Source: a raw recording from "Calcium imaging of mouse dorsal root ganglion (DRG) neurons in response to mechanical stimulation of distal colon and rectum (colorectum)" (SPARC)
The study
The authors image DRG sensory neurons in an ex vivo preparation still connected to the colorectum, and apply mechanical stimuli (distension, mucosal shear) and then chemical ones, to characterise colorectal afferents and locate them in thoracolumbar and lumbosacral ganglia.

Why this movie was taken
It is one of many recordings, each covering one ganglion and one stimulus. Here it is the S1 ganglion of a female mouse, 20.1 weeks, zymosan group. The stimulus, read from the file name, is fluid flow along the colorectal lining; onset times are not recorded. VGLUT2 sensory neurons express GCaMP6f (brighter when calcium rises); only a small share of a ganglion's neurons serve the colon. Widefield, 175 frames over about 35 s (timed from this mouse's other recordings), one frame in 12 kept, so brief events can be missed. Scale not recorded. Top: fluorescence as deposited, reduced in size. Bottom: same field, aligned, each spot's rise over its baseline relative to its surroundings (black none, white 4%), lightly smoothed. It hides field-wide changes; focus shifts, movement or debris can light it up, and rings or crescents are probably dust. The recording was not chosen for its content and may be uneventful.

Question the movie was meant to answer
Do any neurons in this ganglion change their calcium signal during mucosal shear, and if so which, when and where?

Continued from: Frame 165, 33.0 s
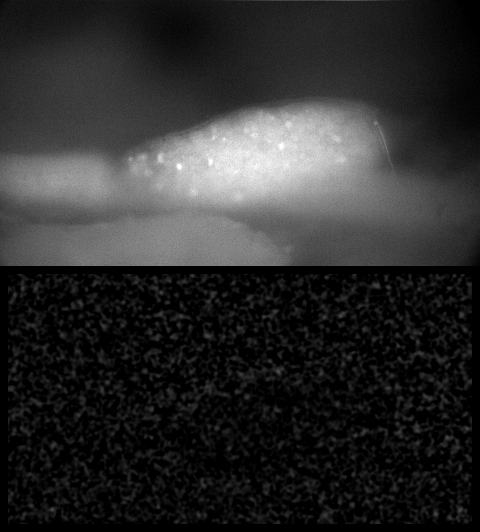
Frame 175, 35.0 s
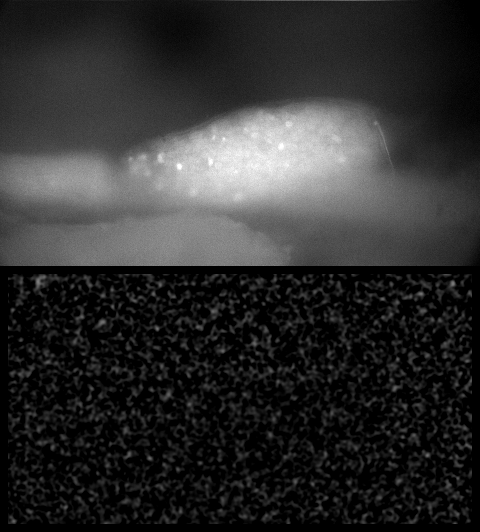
The ganglion ends the recording at rest: no neuron shows a clear calcium rise through 35.0 s, and the resting somata keep their raw fluorescence. The flicker strengthens in the last frame, but equally in cell-free areas and with no soma standing out, so it is not neuronal activity, more likely reduced smoothing at the end of the record.

The third neuron has now been silent for over six seconds, about as long as its earlier gap, but this time the ganglion is no longer being jolted.

Over the whole movie, a few cells changed their calcium: the first neuron in three bursts after a faint first rise, the third in two sustained episodes, the second in one, and a probable fourth in seven brief events. All of this fell between about 5 and 28.6 s, nearly the same span in which the ganglion was displaced and jolted. Shear is therefore the likely drive of the first three, though flow itself was not recorded. The upper-margin neuron also fired before and after that span, so its activity is probably spontaneous.

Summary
The S1 ganglion houses sensory somata, a few of which serve the colorectum. Spikes arriving from a peripheral ending open calcium channels in the soma and brighten GCaMP6f; pumps and exchangers then clear the calcium. Here two neurons were strongly active, a second cell near the lower margin probably responded once, and two more sites flashed weakly and repeatedly.

The first neuron, near the lower margin, rose faintly at 5.0 s, burst strongly from 6.0 s to a raw peak of about 14% at 7.4 s, and recovered by 10.1 s. Smaller bursts followed at 10.5 to 12.1 s and 26.6 to 28.2 s. The second, toward the blunt end, was up from 6.2 to about 9.3 s. The third, inside the ganglion, was active from 7.4 to 13.5 s and from 20.1 to 28.6 s. Its signal fell within about a second each time, so these plateaus probably needed continued spiking. A probable fourth, just inside the second, rose abruptly at 5.6, 7.4, 8.4, 12.1, 15.1, 18.9 and 22.9 s. A small soma at the upper margin flashed before, during and after all this.

The ganglion itself stepped aside at 5.0 s, was jolted from about 6 s and lay still again by 28.2 s.

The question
The movie answers this largely. Calcium clearly rises in the first neuron (6.4 s, falling from its second burst at 11.3 s) and the third (11.3 and 20.7 s), and probably in the second (6.4 s) and fourth (15.3 s). At 35.0 s none is active.

Shear is the likely cause for the first three. Flow onset is not recorded, but the jolting probably marks it. In this ganglion's other shear recording the jolting runs from about 6 to 28 s, and the same three somata switch on at 6.2 to 6.6 s. One repeat does not exclude chance, and decreases or very brief events would be missed. The upper-margin cell fires at 0.0 s and at 30 to 31 s, without jolting, so it is probably spontaneously active.

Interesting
1. The first and third neurons also respond in the same ganglion's recordings labelled as distension, from the first of several roughly five-second episodes, whereas the second shows no clear response to the early steps. The first two would resemble muscular-mucosal afferents, a class an earlier survey did not find in S1 (PMC6513768), and the second a mucosal one. Flow may also stretch the wall. My confidence is moderate; flow with pressure clamped would test it.

2. Here the first neuron adapts quickly and the third holds plateaus, but in the other shear recording the first stays active almost throughout and the third fades. The pattern may therefore reflect where flow presses rather than fixed adapting classes. My confidence is moderate. Repeated flow steps with the receptive fields mapped would separate these.

3. The fourth neuron's rises are alike, about 2 to 3%, mostly three to four seconds apart from 8.4 s, and the upper-margin cell often flashes every 0.6 to 0.8 s. Both look like isolated spikes. After colonic inflammation, other work reports more spontaneous spiking in mouse S1 neurons (PMC4602093); whether zymosan does this here is a guess. Longer recordings without flow, in zymosan and saline mice, would tell.

